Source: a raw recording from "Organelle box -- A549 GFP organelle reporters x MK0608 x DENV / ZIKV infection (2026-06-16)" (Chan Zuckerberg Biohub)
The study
Live A549 human lung adenocarcinoma cells carry one GFP organelle marker and one mCherry virus reporter. Wells combine infection (dengue or Zika) or none with MK-0608, an inhibitor of viral genome replication, or its solvent DMSO.

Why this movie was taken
It is one of 16 fields of well C2, the dengue-infected, DMSO (vehicle) arm; uninfected and MK-0608 wells with this marker were also filmed. Fields may overlap and are not independent replicates. Top left: GFP-TOMM20 (mitochondrial outer membrane). Top right: label-free phase, one plane. Bottom left: mCherry pAL40, a dengue infection sensor; from general knowledge, not the record, such sensors are anchored in the endoplasmic reticulum and move into the nucleus once cut by the viral protease. Bottom right: merge, GFP green, mCherry magenta. Spinning-disk confocal, 0.353 µm per pixel. Only four frames: 0, 6, 12 and 18 h after the first; filming began a few hours after virus was added, dose not given. Cells can move, divide or detach unseen between frames. GFP is a maximum projection that may not span the whole cell depth. Fluorescence is reduced in size, with gamma 0.7 and fixed contrast; bright parts can saturate. No bleaching, drift or focus correction was added.

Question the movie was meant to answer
Do the sensor's distribution, the mitochondria and the cells change over 18 h in this dengue-infected, vehicle-treated well, and if so, when and in which cells?

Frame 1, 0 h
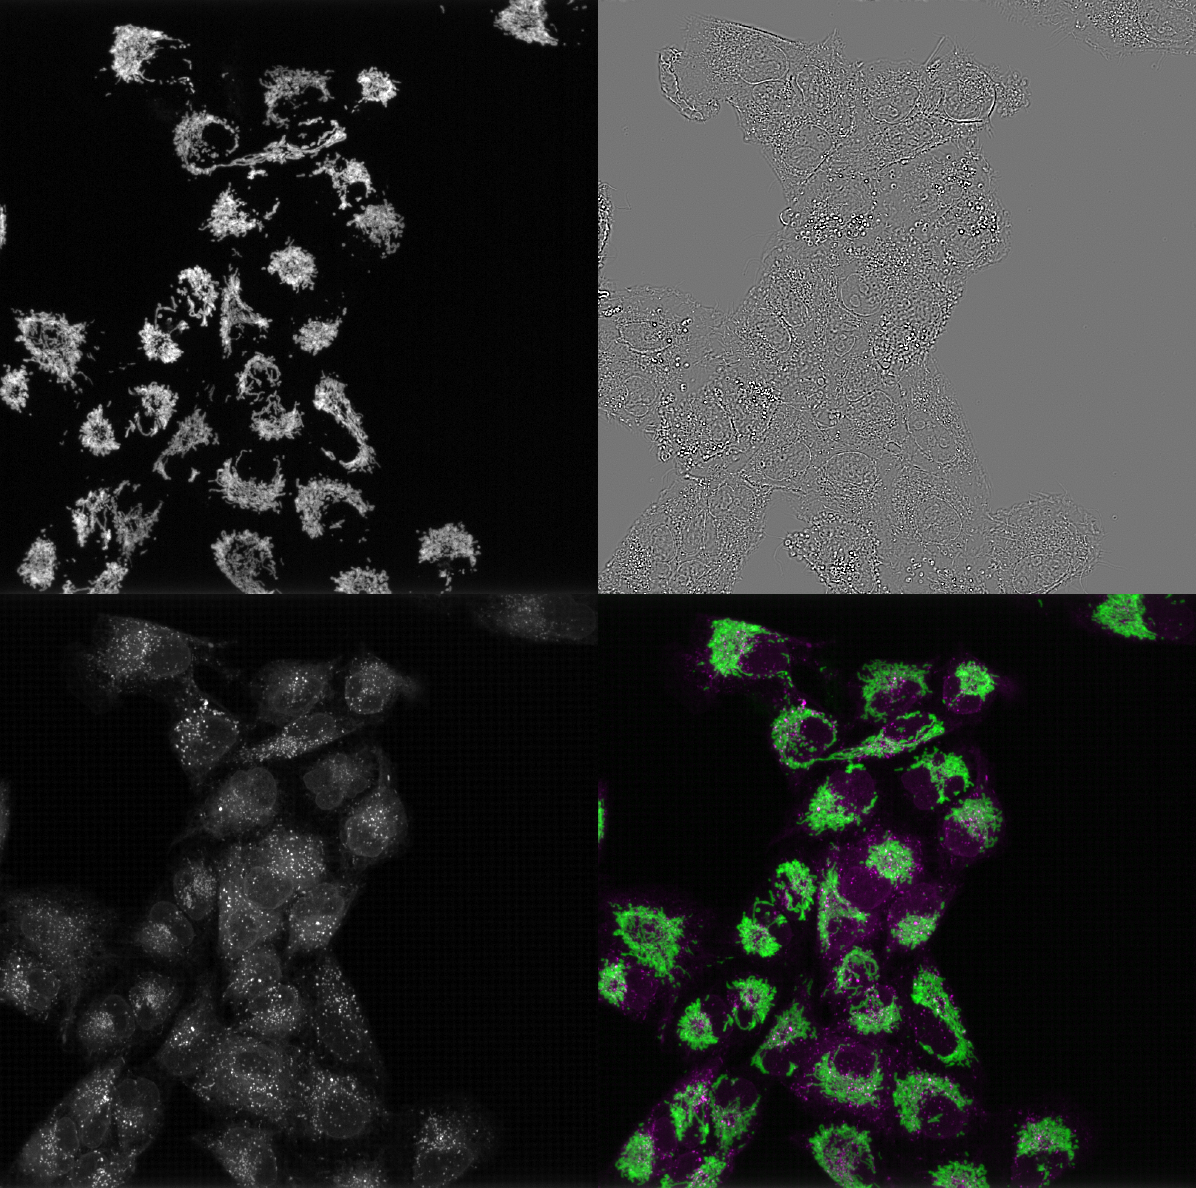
These A549 cells form a loosely spread epithelial island whose mitochondria and virus-protease activity can be followed together. From general knowledge, dengue RNA is translated at the endoplasmic reticulum into a polyprotein that the viral NS2B-NS3 protease cuts, and replication then proceeds on remodelled ER membrane. A sensor anchored there should release mCherry into the nucleus once the protease accumulates, as a similar ER-anchored reporter does (PMC9640912), so nuclear gain reports viral protein production rather than entry. In other work, dengue protease also cleaves mitofusins (PMC4696832), and NS4B elongates mitochondria, so the network could shift either way. DMSO leaves replication unblocked.

At this first time point no cell shows clear sensor activation. The sensor is dim and spread through the cell bodies with bright puncta, and the nuclei are faint, many with a thin rim as expected for ER continuous with the nuclear envelope; none stands out strongly above its cytoplasm. Most nuclei are rounded, but one is already clover-lobed and another notched, so irregular nuclei exist here before any visible cleavage. The puncta are probably lysosomal or aggregated mCherry; uninfected cells with this sensor carry them too. TOMM20 outlines tubular, branched mitochondria gathered beside or around the nucleus, densest on one side in many cells. The cells are flat and attached, some rich in refractile granules, perhaps lipid droplets or vesicles. This fits uninfected cells or infection too early for the sensor to register.

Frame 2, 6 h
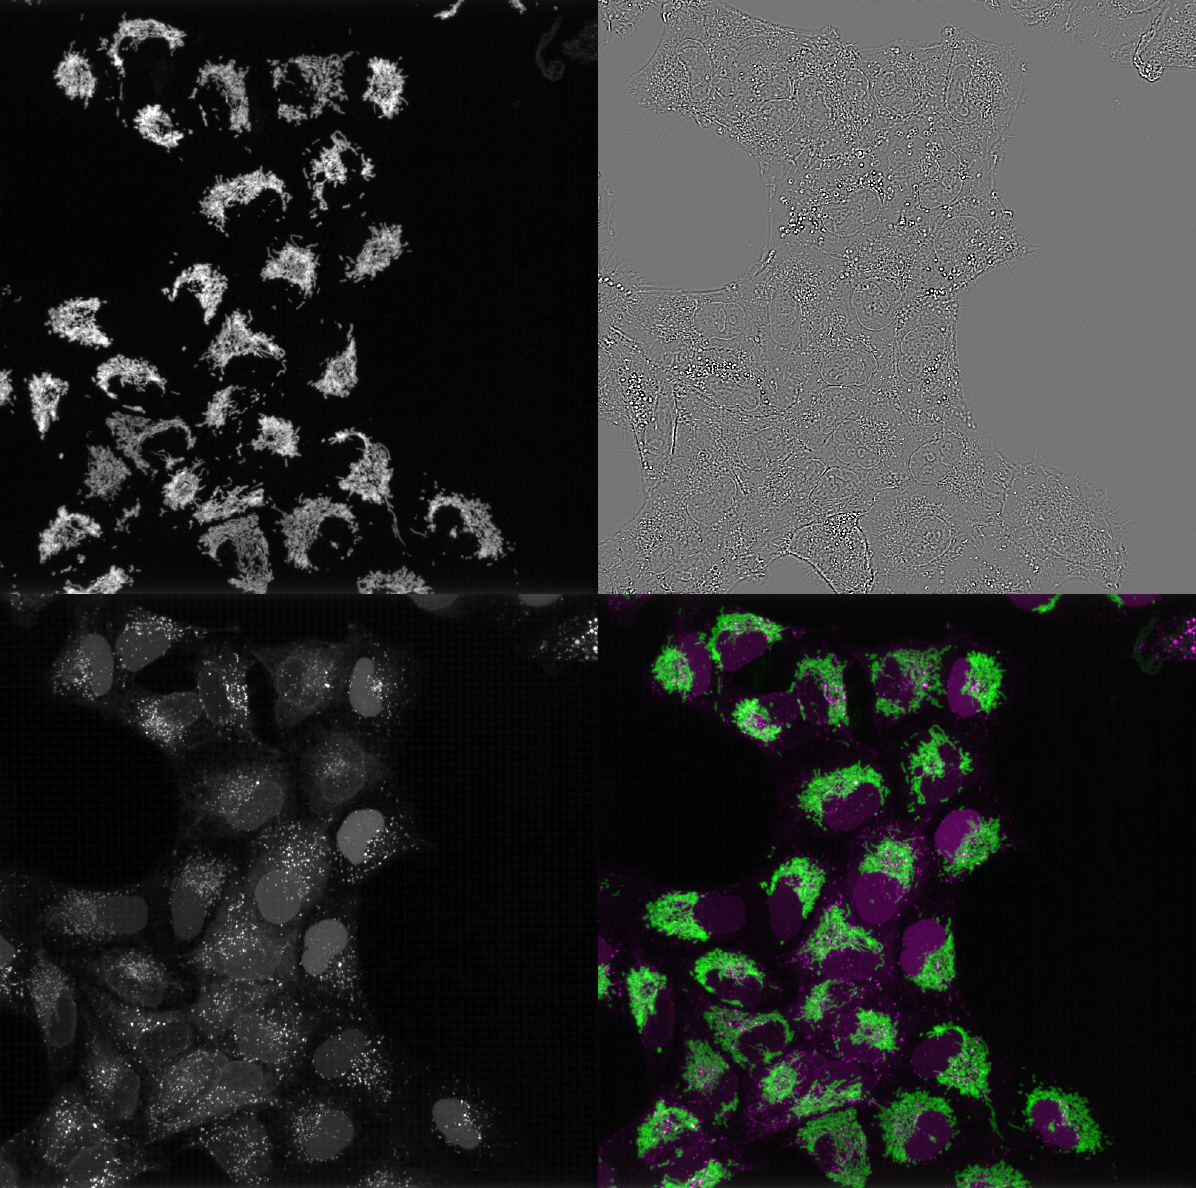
Dengue protease has probably become active in part of the island: about four nuclei now stand well above their cytoplasm in mCherry, and several more are moderately filled, whereas none stood out at 0 h. The cleaved sensor fragment would be entering these nuclei, implying that viral RNA has been translated into enough NS2B-NS3 to cut it. Many neighbours keep dim nuclei, so the response is uneven, as expected if cells took up different amounts of virus or began translation at different times. The strongest responders lie mostly along one free edge, though a single field cannot show that position matters.

Bright puncta persist beside filled nuclei, supporting a separate, perhaps lysosomal, mCherry pool. Mitochondria remain tubular and gathered beside the nucleus in responders and non-responders alike, so protease activity precedes any obvious remodelling here. Cells have shifted and rearranged but stay flat and attached, with no clear death among the responders.

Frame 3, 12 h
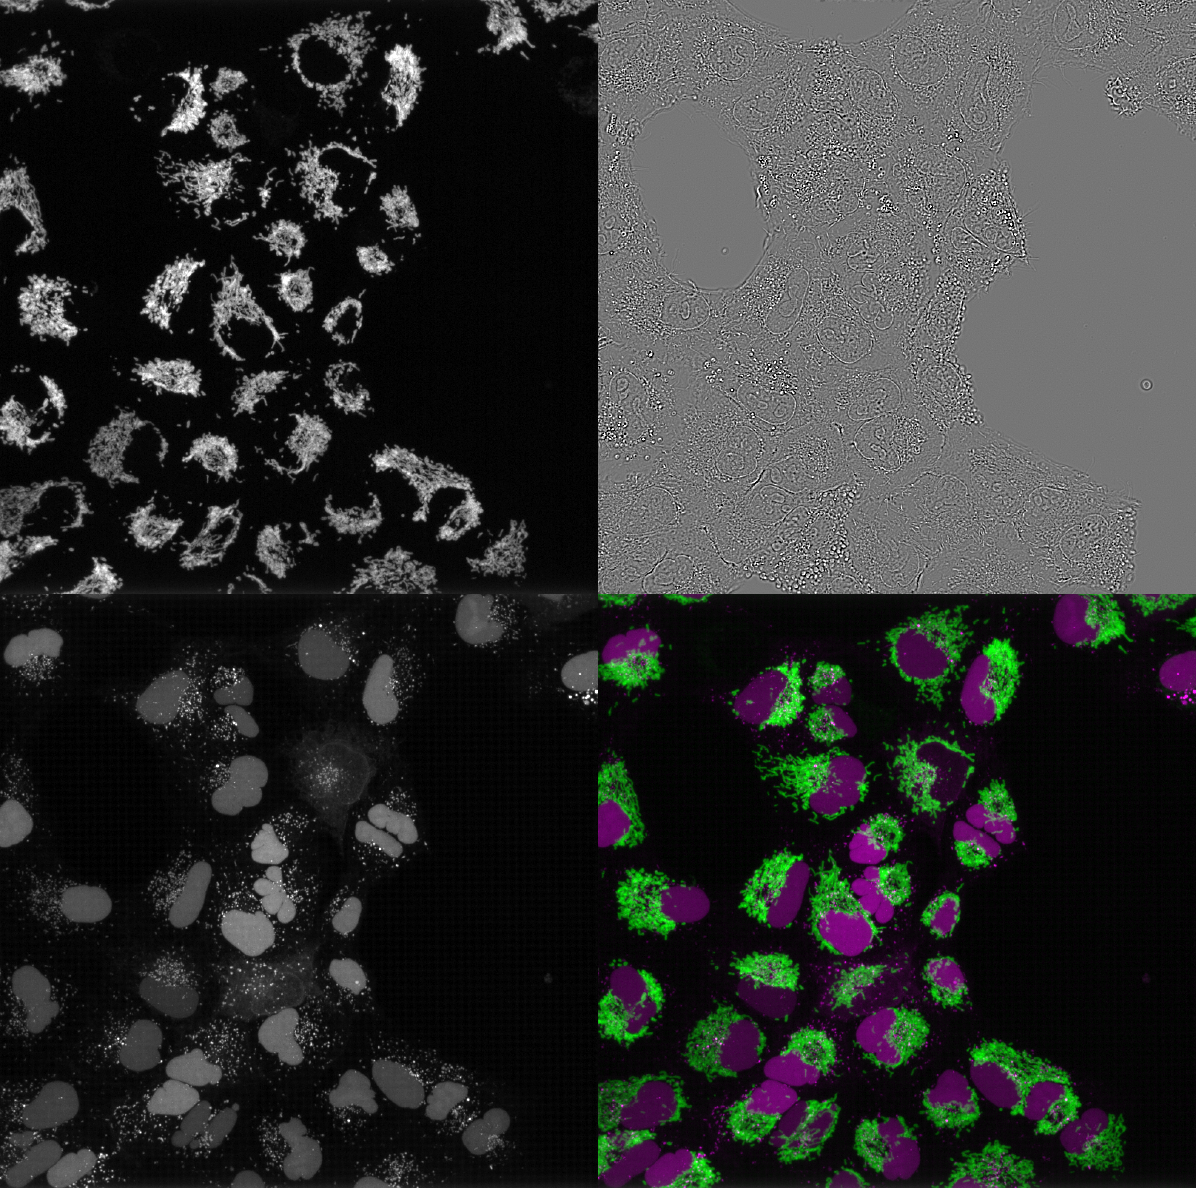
Viral protease activity has probably spread from a minority to nearly every readable cell in the island: most nuclei are now filled with mCherry, while diffuse sensor around the mitochondria has dropped by more than half, leaving puncta, as expected if cleavage drains the ER-anchored pool. Only a couple of central cells clearly keep the uncleaved pattern, including one with a dim nucleus and a visible rim; a few cells with almost no TOMM20 or sensor signal cannot be scored. Such a rapid rise, away from the edge too, probably reflects first-round infections crossing the sensor's threshold at different times, though new spread cannot be excluded.

Many filled nuclei are notched or lobed, one of them deeply. Some irregular nuclei were present from the start, so this shape alone does not mark infection, and filling makes outlines easier to see. In A549 cells infected with West Nile or Zika virus, replication membranes collect on one side of the nucleus (PMC13288479); a similar mass could press on it here. Some small, closely paired nuclei have separate mitochondrial clusters, probably daughters of divisions between frames. TOMM20 still shows mostly tubular mitochondria around or beside nuclei, without clear network-wide fragmentation or elongation. Cells have enclosed a gap and largely remain flat, so widespread activation has not caused mass death.

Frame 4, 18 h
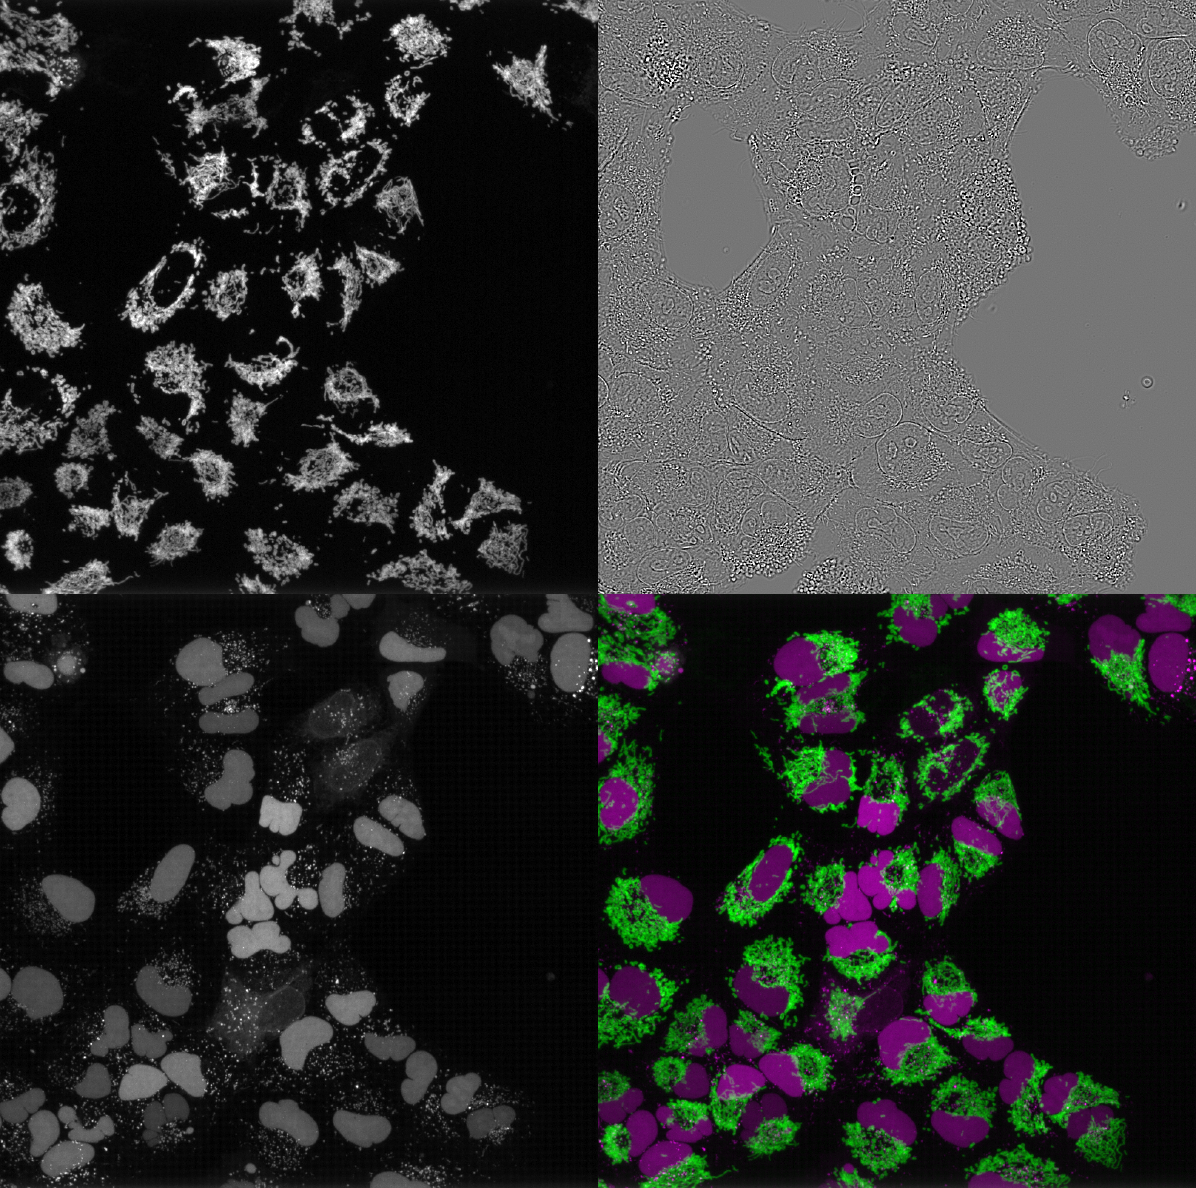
Sensor activation has largely plateaued in extent but not in strength. Most nuclei were already filled with mCherry at 12 h and remain so, and many have brightened further, typically by 10 to 15%, so cleaved sensor is probably still accumulating. The lower central holdout still has a dim nucleus with a visible rim, and has probably escaped productive infection or stayed below threshold. Where the upper holdout sat, two adjacent cells, perhaps its daughters, keep diffuse cytoplasmic sensor and rimmed nuclei no brighter than that holdout's was at 12 h, so they give no sign that cleavage has begun.

Nuclear deformation deepens in some responders. Several bright central nuclei are deeply lobed, one wrapping around a ring of mitochondria, whereas the low-sensor nuclei are rounded or only mildly folded. A perinuclear replication compartment pushing into the nucleus could do this, though abnormal mitosis or lobing that existed before activation could also contribute. Mitochondria gather in many of these notches, some around a hollow centre, but remain tubular, so no general fragmentation is visible. One exception lies at the upper edge of the field: a rounded cell with a small, round sensor-filled nucleus about 7 µm across, punctate mitochondria and coarse granular contrast, probably dying. Otherwise cells stay flat and attached.

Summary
Dengue RNA is translated at the endoplasmic reticulum into a polyprotein that the viral NS2B-NS3 protease cuts. The sensor probably sits in the same membrane and releases mCherry into the nucleus when cleaved, so nuclear filling reports viral protein production, not entry. At 0 h the A549 cells held diffuse sensor with bright puncta, and no nucleus stood out. By 6 h about four nuclei were strongly filled and several moderately. By 12 h nearly all readable nuclei were filled and diffuse perinuclear sensor had dropped by more than half, leaving puncta. At 18 h this state persisted with modestly brighter nuclei and only a few low-sensor cells. Staggered onset probably reflects unequal viral input or translation, although second-round infection cannot be excluded. A few nuclei were lobed or notched from the start; by 12 h many filled nuclei were notched, and by 18 h a central group was deeply lobed, with mitochondria gathered in the hollows. TOMM20 showed a mostly tubular network throughout. The island filled in and stayed attached apart from one probably dying cell at 18 h, so widespread protease activity did not bring visible mass death.

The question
The movie answers this partly. Sensor redistribution is clear: absent at 0 h, limited to a minority at 6 h, nearly general at 12 h and sustained at 18 h. A lower central cell kept the uncleaved pattern at 12 and 18 h, as did two neighbouring upper cells at 18 h. Mitochondria showed no clear change in form by eye; they already lay beside the nucleus at 0 h, and later many sat in nuclear hollows. Cells rearranged and probably divided with little visible death, although detachment between frames could be missed. Attribution to dengue is supported by uninfected fields, where nuclei did not fill over 18 h, and by a second field of this well with similar timing. In one dengue field with MK-0608, nuclei also filled, but later, so filling may need only translation of incoming RNA or the block may be incomplete. Six-hour intervals cannot order events within single cells.

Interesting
1. Some nuclei with cleaved sensor became deeply lobed around mitochondria. In A549 cells infected with West Nile virus, mitochondria condense with replication membranes on one side of the nucleus (PMC13288479), so such a mass may press on it; faulty mitosis is an alternative. Because lobed nuclei also occur at 0 h here and in uninfected wells, a link to infection is only suggestive. Blind scoring of nuclear shape with a lamin marker in all arms, plus ER, tubulin and dsRNA labels, would test this.

2. A few cells kept uncleaved sensor among activated neighbours. They may have escaped infection, restricted translation through interferon signalling, or would respond later. Their existence is clear, but the identity of the upper pair as daughters of the 12 h holdout is only probable. NS3 staining and an interferon-response reporter, with and without JAK inhibition, would test this.

3. More nuclei, including small close pairs, appeared while the sensor was activated, suggesting that infected cells still divide. Migration into the field could contribute, so confidence is moderate. Tracking with a histone marker at short intervals, compared with uninfected wells, would measure division and show whether mitosis affects nuclear sensor.

